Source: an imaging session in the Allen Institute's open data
# Busiest when there is least to see: layer 2/3 of one mouse's visual cortex

The excitatory cells in this patch of primary visual cortex were twice as active in front of an empty grey screen as in front of a bold moving grating. Each step up in contrast made the layer quieter, while its report of the direction of motion improved until it was nearly perfect. Some of the cells that strong gratings silenced were good detectors of faint ones. A few cells fired mainly when a fast grating disappeared.

Near the end of the hour the same relation appeared unplanned. For about three minutes the cortex largely lost track of the gratings on the screen, and its activity went up.

## The circuit and the experiment

Layer 2/3 pyramidal cells receive visual input from layer 4, excite one another and send the result to other cortical areas. Local inhibition shapes what they send. In the standard account, somatostatin (SST) interneurons are recruited by large, strong stimuli, and VIP interneurons inhibit the SST cells and so release the pyramidal cells. Using similar gratings, Millman and colleagues (eLife, 2020) found that VIP cells prefer low contrast, SST cells prefer high contrast, and layer 2/3 holds more low-contrast pyramidal cells than deeper layers do. No interneurons were recorded here, so every statement below about inhibition is an inference.

The mouse was a four-month-old female whose Cux2-lineage excitatory cells made the calcium indicator GCaMP6f. She was head-fixed, free to run on a disc, and had no task. Eight planes, 93 to 256 µm deep under one 400 µm square of cortex, were imaged about 9.5 times a second for 63 minutes. They held about 497 distinct cell bodies, counting once any cell seen in several planes. This account concerns the 269 with clear calcium transients.

Gratings drifted in one of eight directions for 2 s, with 1 s of grey between them. In a contrast block they drifted at 1 cycle per second (1 Hz), at contrasts from 5 to 80%. In a speed block contrast stayed at 80% and drift ranged from 1 to 15 Hz. The mouse saw a 14-minute block of each kind, six minutes of grey, and then both kinds again.

Activity is given as height above a cell's resting fluorescence, in units of that cell's standard deviation (SD) over the session, with the glow of the surrounding tissue (neuropil) removed. The familiar result held: 183 cells (68%) distinguished among the gratings, and direction signals appeared within about 0.2 s of onset.

## Contrast quiets the layer

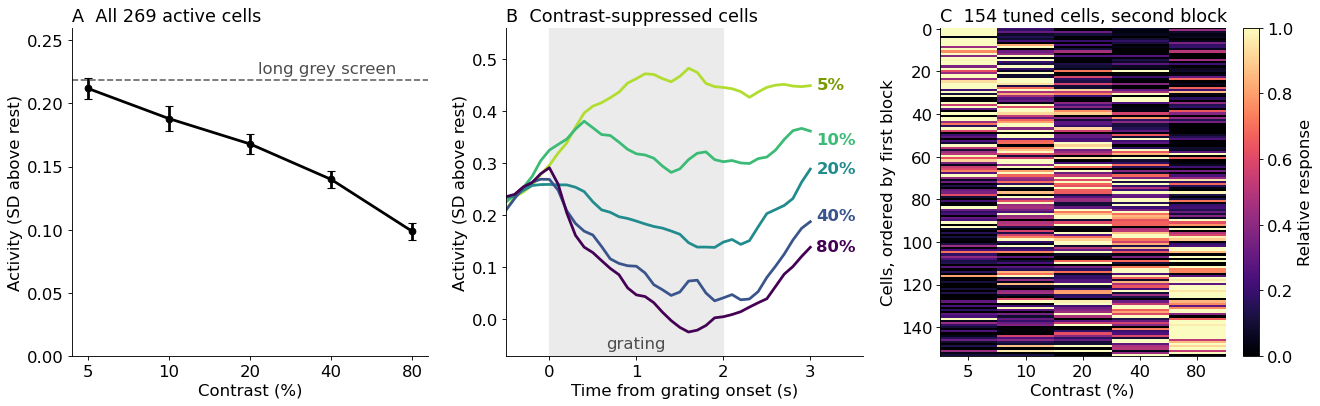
Mean activity was 0.22 SD during the long grey period, and stayed there for all six minutes. It was 0.21 during 5% gratings and fell at each doubling of contrast, to 0.10 at 80% (panel A). Occasional blank trials, just a few seconds of grey among the gratings, gave an intermediate 0.16.

Eighty cells (30%) became reliably less active as contrast rose. Only 22 (8%) became more active when all directions were pooled, and chance would give one or two of each. The suppression was nearly complete. Cells identified in one contrast block fell, in the other block, from 0.44 SD at 5% contrast to 0.05 at 80% (panel B). Their inferred firing halved within about 0.2 s of the onset of a strong grating.

The layer's activity fell just as steeply when the mouse stood still, and it still halved without the brightest tenth of the cells. The neuropil also dimmed with contrast, but its signal has been subtracted in full; a milder correction raises the count to 123 suppressed cells.

Suppressed cells were somewhat commoner in the upper four planes than in the lower four (38% against 25%). However, there was no smooth trend with depth, and suppression was found more often in bright cells (42% of the brightest third, 17% of the dimmest). The session therefore does not establish a special superficial class.

The likely mechanism is that a large, strong grating recruits inhibition that reaches most cells, while its excitation reaches only the few tuned to it. Those few respond vigorously, but they do not make up for the ongoing activity that the others lose.

## Many suppressed cells are detectors of faint motion

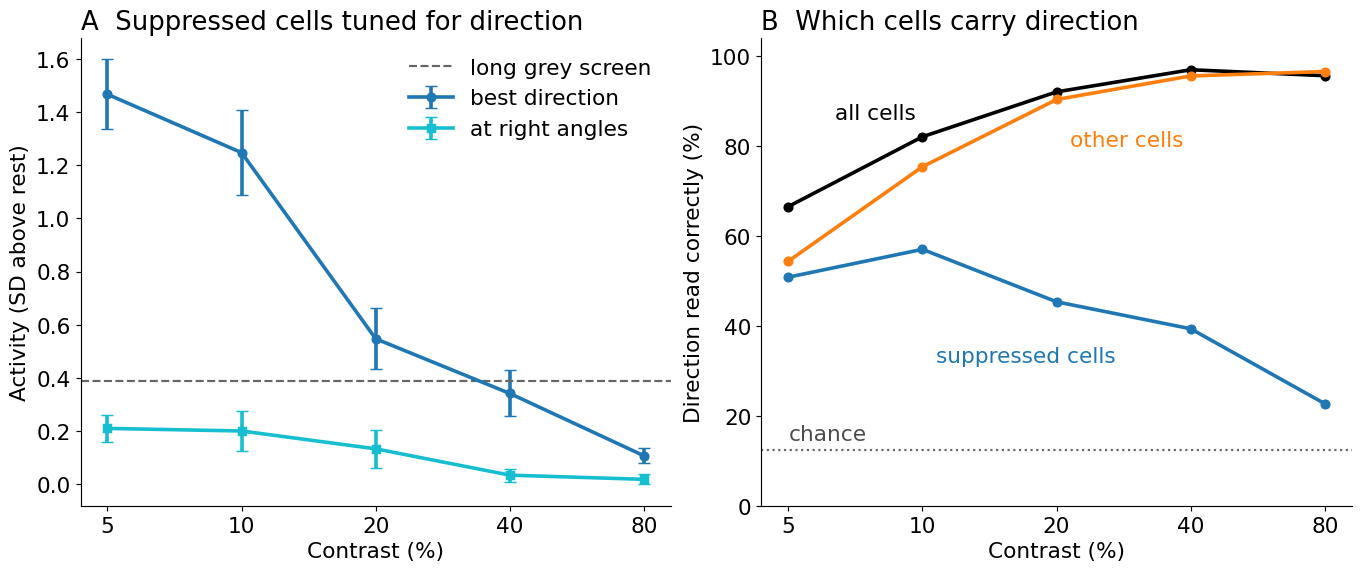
The 80 suppressed cells covered two behaviours. Forty-nine had no detectable preference for direction. They were as active under a 5% grating as on grey (0.43 and 0.44 SD), and contrast simply turned them down, to 0.01 at 80%.

The other 31 were driven by faint gratings. A 5% grating moving in their best direction raised them to about 1.5 SD, from 0.4 on grey. The same grating at 80% pushed them below their grey level, to about 0.1 (panel A). One direction of motion could thus excite or suppress a cell, depending only on its strength. By the strictest test, with cells chosen in one block and measured in the other, the excitation was 1.5 to 3 times the grey level.

The suppressed cells shared the job of reporting direction at low contrast, and gave it up as contrast rose (panel B). At 5% contrast their activity identified the direction on 51% of single trials, where chance is 12.5%. The other cells, more than twice as numerous, managed a similar 54%, and an equal number of them only 37%. At 80% contrast the suppressed cells had dropped to 23% and the others had reached 96%. All cells together were right on about two trials in three even for the faintest grating.

Cells divided the range of contrasts among them. Of the 154 tuned in the contrast blocks, 39 preferred 5% contrast, 23 preferred 10%, 29 preferred 20%, 30 preferred 40% and 33 preferred 80%. These preferences largely held between blocks more than half an hour apart (rank correlation 0.65; panel C of the first figure). Cells preferring the lowest contrast were also the most active on grey, at 0.58 SD against 0.10 for those preferring the highest.

A plausible reading is that these cells sit close to threshold. A little tuned input is enough to fire them, until the inhibition recruited by stronger input overtakes it. This fits the VIP and SST scheme, with one exception. Millman and colleagues found a slight bias toward front-to-back motion in layer 2/3 at low contrast. Here only one of the 41 cells tuned at 5% preferred that direction, assuming the same screen convention.

## A few cells fire when fast motion ends

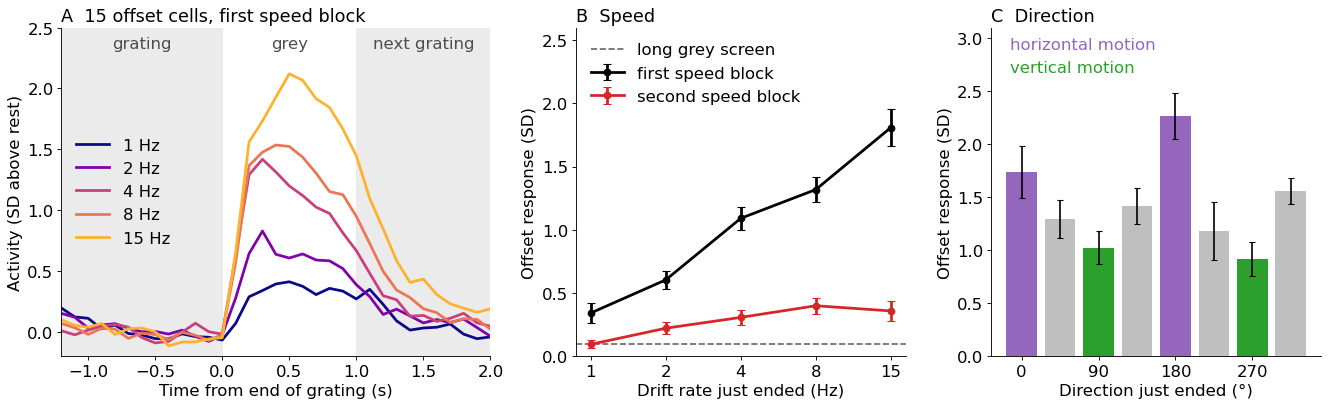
Fifteen cells (6%) fired mainly in the one-second gaps between gratings, although a few of them also responded to particular gratings. As a group they stayed at rest during the grating and burst when it vanished, twelve of them reaching half their peak within 0.3 s (panel A). Jittering the stimulus times produced at most two such cells. They were scattered over seven of the eight planes, and their signal rose about seven times as much as that of the neuropil around them.

The burst reported the speed of the grating that had just ended. In the first speed block it was 0.34 SD after 1 Hz, 1.1 after 4 Hz and 1.8 after 15 Hz (panel B). The same rise appeared in trials not used to pick the cells. It needed no practice, since the first 15 Hz grating of the session was followed by a full response.

These cells were not simply returning to a high activity on grey. During the long grey period they averaged only 0.09 SD, and just five of them belonged to the contrast-suppressed group. On the eight occasions when a blank trial followed a fast grating, the burst, large on only two of them, mostly faded by itself within about two seconds. The cells signal a transition.

One candidate mechanism is rebound. Fast gratings might hold these cells under strong inhibition, which then decays sooner than their excitation. Another is that the rebound arises in the retina or thalamus and is inherited. Calcium imaging cannot see inhibition in a cell that is already silent, so both remain guesses.

## The end of horizontal motion counts double

As a group, the offset cells preferred one axis of motion (panel C). After gratings of 4 to 15 Hz, their burst was 2.0 SD if the motion had been horizontal and 1.0 if it had been vertical. Thirteen of the 15 leaned this way, about half of the group clearly so. The ratio was the same with the mouse standing still, and similar in the second speed block, although responses there were too small for certainty.

Horizontal flow is what a moving mouse sees to its side, and layer 2/3 is known for "mismatch" cells that fire when such flow halts during running. In the first speed block the offset burst was indeed larger during running, 2.0 SD against 1.25. But the gratings were never coupled to the disc, the burst was strong in a stationary mouse, and both horizontal directions worked. Running speed changed by less than 1 cm/s on average when a grating ended.

Muzzu and Saleem (Cell Reports, 2021) showed that halting a grating evokes mismatch-like responses without any coupling to movement, mostly in cells that prefer slow speeds. The cells here may be relatives of those, although here the grating vanished instead of stopping, and that study found no directional bias. Eye movements, which were not measured, could also contribute to a horizontal bias.

## A strong grating leaves a brief after-effect

The suppressed cells recovered gradually. One second after a strong, slow grating ended, their fluorescence had regained about a quarter of its grey-screen level, and their inferred firing, which lags less, about half. In this protocol, therefore, the gap between gratings is not a neutral baseline: some cells are still held down while the offset cells are bursting. Even so, the suppressed cells' inferred firing to a following faint grating did not depend on the previous contrast.

Cells responding to a grating they preferred may have carried a trace. Their response was 19% smaller after an 80% grating than after a weaker one (95% interval, 5 to 30%). However, the mouse also ran less often after 80% gratings, and allowing for this leaves a loss of about 13%, at the edge of what the session can detect. The contrast of the following grating, which serves as a control, had no reliable effect.

Repeating a direction cost nothing extra. Responses after a strong grating of the same direction were, if anything, larger than after one at right angles (ratio 1.25, interval 1.00 to 1.53), though lingering calcium may contribute. This argues against fatigue of the cells that had just fired. A small, brief reduction in gain shared across the network, or inherited from its inputs, would fit better.

## Running amplifies responses but does not lift the suppression

The mouse ran on 18% of trials. Running multiplied responses to preferred gratings by 1.7, with a factor between 1.6 and 1.9 in each of the four blocks. Such gain is well known. Here it was about 1.3 for faint gratings and 1.8 for strong ones, so it gave no special help to weak stimuli, although the estimate rests on fewer than 40 running trials of each kind.

On grey, running left the layer's mean activity unchanged (0.22 SD against 0.21) and raised its inferred firing by only about a fifth. This matters because the mouse ran for half of the long grey period, which might otherwise have explained its high activity. The suppressed cells did gain from running on grey, rising from 0.35 to 0.49. Under an 80% grating they stayed near rest whether she ran or not. Whatever disinhibition accompanies running was too weak to overcome the effect of a strong grating.

## Late in the hour, visual responses faded and activity rose

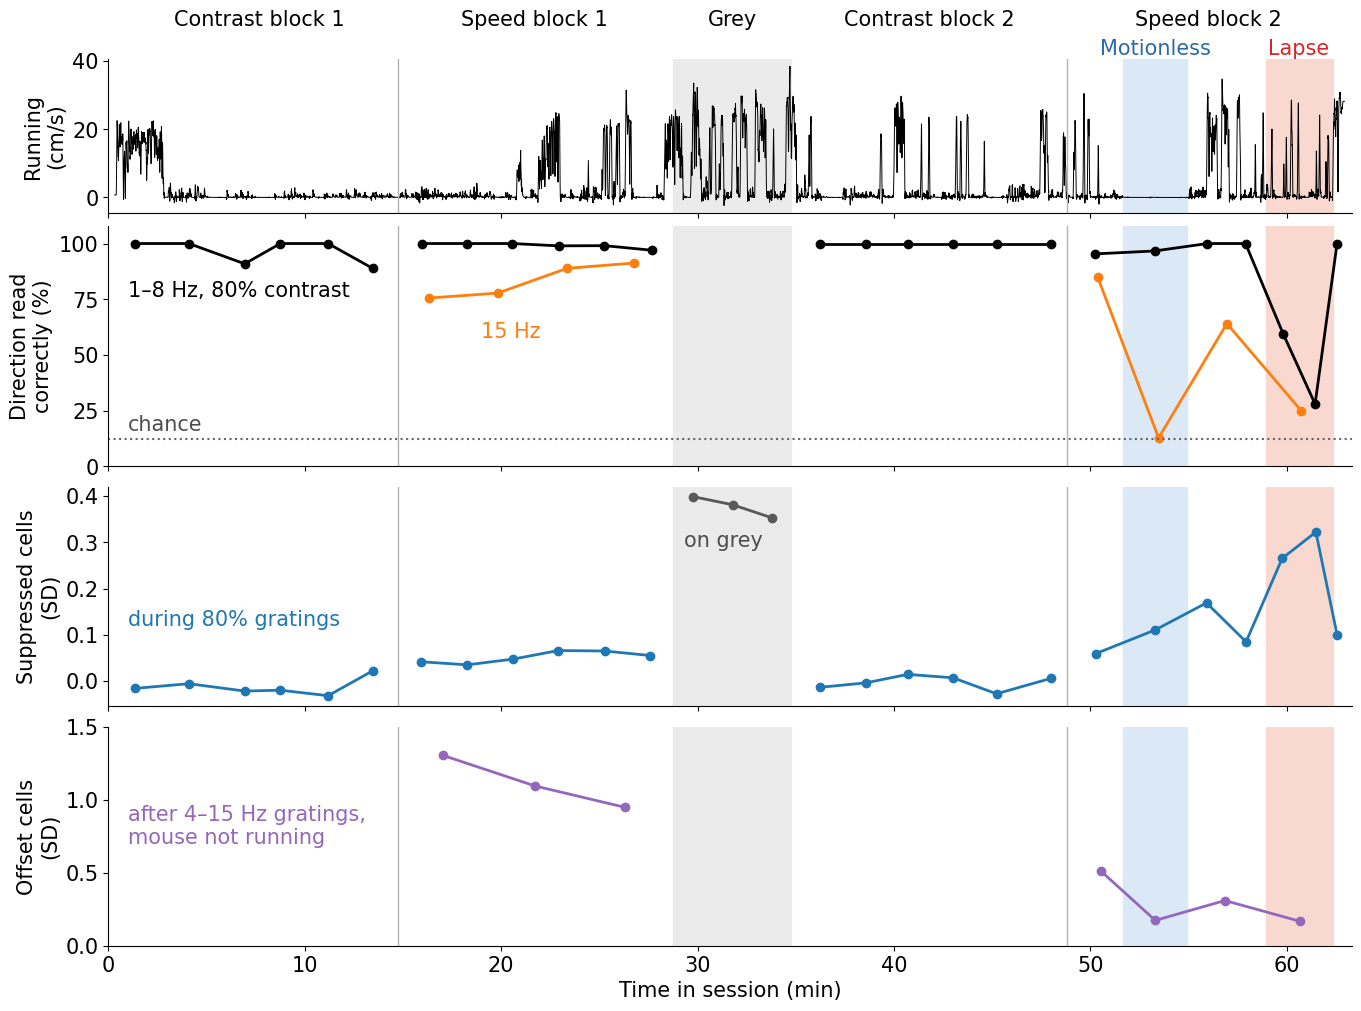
The second contrast block largely reproduced the first, with responses to preferred gratings at 96% of their earlier size. The second speed block did not reproduce its predecessor.

Over its first ten minutes, responses weakened, most of all to the fastest motion. Responses to preferred gratings of 1 to 8 Hz fell to about two-thirds of their earlier size, yet the population still identified their direction on 99% of trials. At 15 Hz responses fell by more than half, and correct identification dropped from 85% to 52%. The worst stretch was minutes 52 to 55, the mouse's longest motionless spell of the session. The 15 Hz direction signal was then near chance, against 74% in the remaining minutes, and the layer's mean activity did not rise.

Over the same ten minutes the offset burst after fast gratings shrank to a quarter, from 1.44 to 0.35 SD, and declined in 14 of the 15 cells. It shrank as much when only stationary trials were compared. It also fell to a third in the seven offset cells whose resting brightness was undiminished, which argues against their having drifted out of focus. Habituation may well contribute, because on trials without running the burst had already declined during the first speed block, from 1.3 to 1.0 SD.

Then, from about minute 59 to minute 62, the direction signal failed at all speeds. Direction could be read on only 40% of 65 trials, and responses to preferred gratings fell to about a quarter of their size in the first speed block. Meanwhile the suppressed cells escaped, rising from 0.05 to 0.32 SD late in the grating, and the layer's mean activity nearly doubled, from 0.10 to 0.19. The pattern of activity across cells came to resemble that on the grey screen, with a correlation of 0.58, against −0.03 in the first speed block. When the mouse began a sustained run in the last half minute, all nine remaining gratings, none faster than 4 Hz, were identified correctly. Individual cells slowly brightened or dimmed through the hour, probably as the focus crept, but neither this nor habituation would explain so abrupt a recovery.

During the lapse the cortex behaved as though the screen had faded toward grey. My guess is that less light or less contrast was reaching the retina, through a narrowed pupil or a partly closed eyelid. In anaesthetised mice, visual cortex follows fast gratings somewhat less well in dimmer light (Rhim and colleagues, Scientific Reports, 2021), which could explain why 15 Hz suffered most. Drowsiness acting on the thalamus is another possibility, and would suit the motionless spell in particular. Continuous sleep during the lapse is unlikely, because the mouse made several short runs. No measurement of the eye was available to decide.

## What this session adds

Millman and colleagues had already shown that layer 2/3 contains low-contrast cells, and that as a whole it responds more to faint gratings than to strong ones. This session shows how far that can go in one local population: three in ten active cells were turned down by contrast, they carried about as much of the direction signal at 5% contrast as all the rest together, and they became active again when visual responses lapsed. It also shows a small group that reports the end of fast, mainly horizontal, motion.

These are observations from one hour in one mouse, and they omit the 46% of cells that were too quiet or too dim to measure. Within those limits, the total activity of this layer was a poor guide to how much it was seeing. The information lay in which cells were active.

